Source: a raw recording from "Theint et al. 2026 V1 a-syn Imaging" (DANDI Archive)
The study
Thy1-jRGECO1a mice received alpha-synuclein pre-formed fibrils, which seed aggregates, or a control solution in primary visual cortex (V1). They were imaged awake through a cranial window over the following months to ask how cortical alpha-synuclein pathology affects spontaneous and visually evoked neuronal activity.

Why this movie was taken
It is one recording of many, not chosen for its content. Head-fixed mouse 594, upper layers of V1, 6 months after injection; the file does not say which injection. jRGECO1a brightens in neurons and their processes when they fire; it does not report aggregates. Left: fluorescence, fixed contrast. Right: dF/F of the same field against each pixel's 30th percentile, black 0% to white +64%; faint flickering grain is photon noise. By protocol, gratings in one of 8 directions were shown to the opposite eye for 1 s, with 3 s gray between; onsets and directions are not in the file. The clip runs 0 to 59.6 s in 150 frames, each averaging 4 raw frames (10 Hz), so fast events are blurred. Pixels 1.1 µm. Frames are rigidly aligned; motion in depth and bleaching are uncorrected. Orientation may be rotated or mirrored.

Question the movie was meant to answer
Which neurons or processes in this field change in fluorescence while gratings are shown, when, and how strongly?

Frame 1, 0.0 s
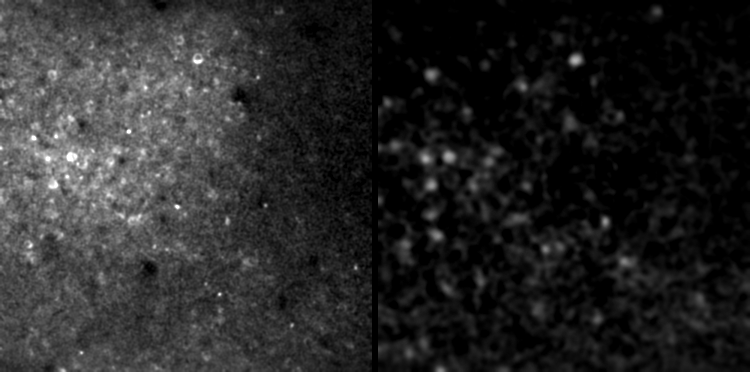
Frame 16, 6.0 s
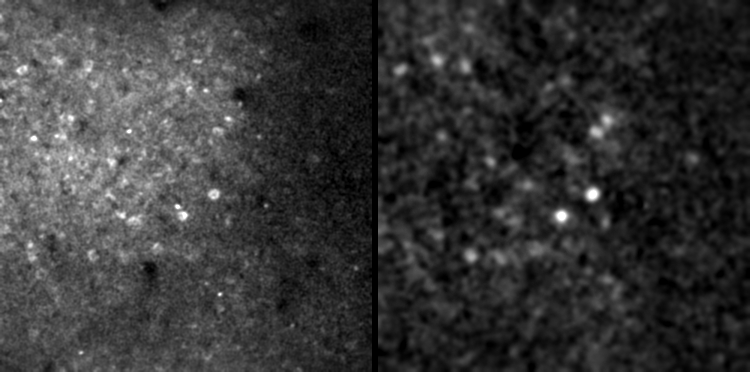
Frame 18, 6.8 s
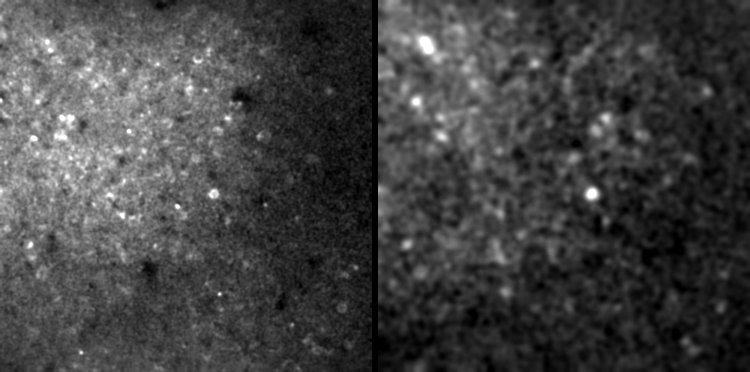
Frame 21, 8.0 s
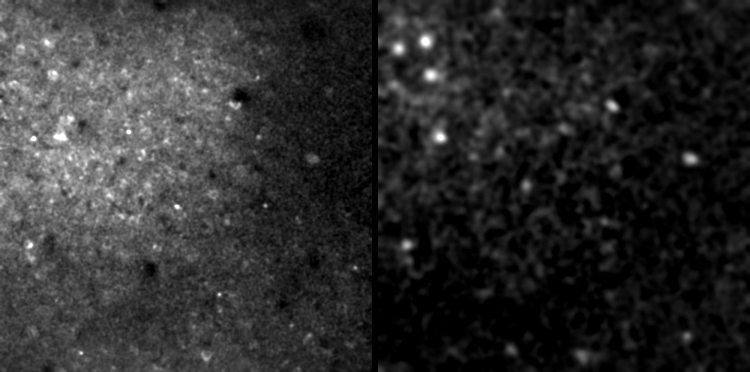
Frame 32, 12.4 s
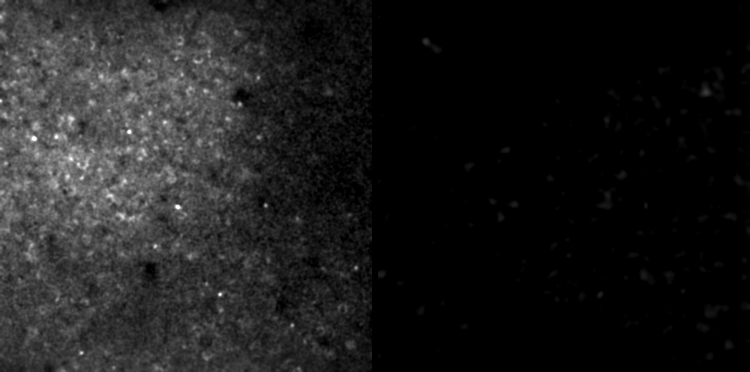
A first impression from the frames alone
Different neurons seem to hold different preferred phases, spread over more of the cycle than a 1 s grating. Seen, from noted event times modulo 4 s: central ring neuron about 1.2-2.4; lower-gap soma 2.0 (38.0 and 50.0 s); inner-flank pair 2.8-3.2 (22.8-23.2 and 54.8 s); lower-field neuron 3.2-3.6 (23.2-23.6 and 55.6 s, with a weak spot at the same place at 47.6 s); inner-edge neuron 0.0-0.8. Together these span roughly 2.5-3 s. Established: sensor decay in these mice is under 0.2 s at half-height, so slow clearance should not spread phases this far. Inference: the population may divide into onset, sustained, offset and delayed responders, so activity is relayed through the gray period as well as the grating. The 4 s repeat score alone would hide this.

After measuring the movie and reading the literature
Visual neurons keep two preferred stimulus-cycle times
In this one-minute clip about 58 of 304 active spots follow the 4-second stimulus rhythm, most of them in one shared window of about 1.2 seconds (probably the grating) and about 11-15 of them about 1 second earlier, so there are two main preferred times rather than a continuous spread.

Not testable here: stimulus onsets and directions are missing, so onset, offset and suppressed cells cannot be told apart directly, and the source paper could not be opened.

The reader proposed that neurons in this field keep different phases over 2.5-3 s of the 4 s stimulus cycle and so relay activity through the gray. I tested all 304 active spots over 15 cycles.

Phase-locking is real. Sixty of 304 spots lock on odd cycles and 51 of those 60 keep their window on even cycles; false periods give 10-16, the chance number. Locking recurs in 4 of 4 other grating movies and not in the spontaneous one. Averaging active cells hides it here.

The spread is mainly two windows. Of 59 locked spots, 34 fire at 2.8-3.6 s and 15 at 1.6-2.4 s (p 0.010, 11 of 15 in the same window); 10 at 0-0.8 s fail. The early group also passes in the reversed and half splits, although only 6 of 12 and 6 of 11 keep the window. Against a strict two-window account, 4 late spots replicate in the half split (p 0.008). Among the named cells the inner-flank pair fires in the main window, lower-gap soma and central ring earlier, the lower-field neuron is not locked, and the inner-edge neuron is a suggestive late cell.

Main-window patterns repeat after eight cycles in 5 of 5 grating movies, as eight directions in fixed order would give. Start-frame arithmetic fits the main window being the grating in 4 of 5 grating movies, not mouse 758. This is inference. The early spots would then be active in the mid-to-late gray. Whether the grating suppresses them is not shown: their minimum comes after the main window, and only 9 of 13 drop below their mean in it. An on-then-off sequence remains possible, about 20%.

The early group depends partly on neuropil subtraction: p 0.067-0.077 without it, 0.035 or better with it. Planar motion is not locked; sharpness is weakly so (p 0.049). The group is found in 1 of 4 other grating movies, from the same mouse at 1 month, and not at 3 months or in mouse 323.

A four-stage relay is not supported. The nearest known result, stimulus-activated and stimulus-inhibited ramp-up cells in mouse visual cortex (PMC13496207), already covers two such classes, and V1 cells ramping in the gray are reported (PMC10849505). What is left is one more example, from one mouse of unknown injection, with no tie to alpha-synuclein.

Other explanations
1. Early window = grating on, main window = grating off (about 20%). For: the windows are consecutive, each about 1.2 s. Against: main is the dominant 8-lag-patterned neuropil peak in every grating movie, the early group is missing in two, start-frame arithmetic. Needs onsets.
2. Neuropil subtraction makes or sharpens the early group (about 10%). For: weaker at coefficient 0, stronger at 1.0. Against: the uncorrected fold has the same shape, and lower-gap transients are visible in the supplied dF/F.
3. Full onset / sustained / offset / delayed relay (about 7%). For: 4 late spots replicate in one split; the inner-edge cell. Against: 10 late spots fail odd to even; one named cell is not locked.
4. Anticipation of the next grating (about 5%): not separable at a fixed interval.
5. Motion, depth shift, noise (about 3%): x/y shift not locked, spontaneous movie negative; sharpness p 0.049 and 3 of 7 puncta at p<0.03 speak mildly for some.
6. Slow sensor decay: published half-decay 110-180 ms, too short, and it cannot advance a response.

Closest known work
PMC13496207 (opened, passages read), nearest: layer 2/3 of mouse medial visual and parietal cortex, passive; stimulus-activated (ramp-down) and stimulus-inhibited (ramp-up) neurons, the latter 17-43% of excitatory cells in visual cortex; ramps are recovery from the stimulus, not prediction. Same: two main response classes, one active in the interval. Differs: area PM/VISa, GCaMP8f, 0.2 s audiovisual stimuli, shorter intervals, known onsets.
PMC10849505 (opened, passages read): V1 L2/3; cells active about 300 ms after gray onset and others ramping to the end of the gray, present before training. Differs: grating sequences, 800 ms gray.
PMC6181368 (opened, passages read): Thy1-jRGECO1a half-decay 110-180 ms; the read passages do not treat gray-period cells.
PMC8643497 (listed in a check, not opened): circuit dysfunction after alpha-synuclein seeding.
Left as new: only that such a minority can be seen in Thy1-jRGECO1a V1 with 1 s gratings and 3 s gray, in 2 of 5 grating movies, both from one mouse.

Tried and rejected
Active-cell average periodogram: no 4 s peak. Phase histograms without neuropil control: dominated by shared neuropil. A first early window, one bin too early, gave 6 spots with 1 replicating and 47 main spots; the window was then moved to 1.6-2.4 s using this clip, so the window choice is not independent, although spots were chosen on training cycles only. The phase correlation of 0.77 (69 of 304 spots at FDR 5%) used spots chosen on all cycles and is mildly circular. Slow drift was removed with a 12 s running mean in the main tests. Best-fit periods of 3.985-4.02 s imply up to about 0.3 s drift over a clip, under one frame. Strong z values come from 15 cycles and about two presentations per direction.

Processing: averaging to 0.4 s blurs timing by one bin but cannot create a 4 s, cell-specific phase (false periods and the spontaneous movie are negative). The 59.6 s excerpt limits power. The 30th-percentile dF/F display was not used for the tests; they use the left fluorescence panel, 8-bit and contrast-limited. My neuropil subtraction does affect the early group.

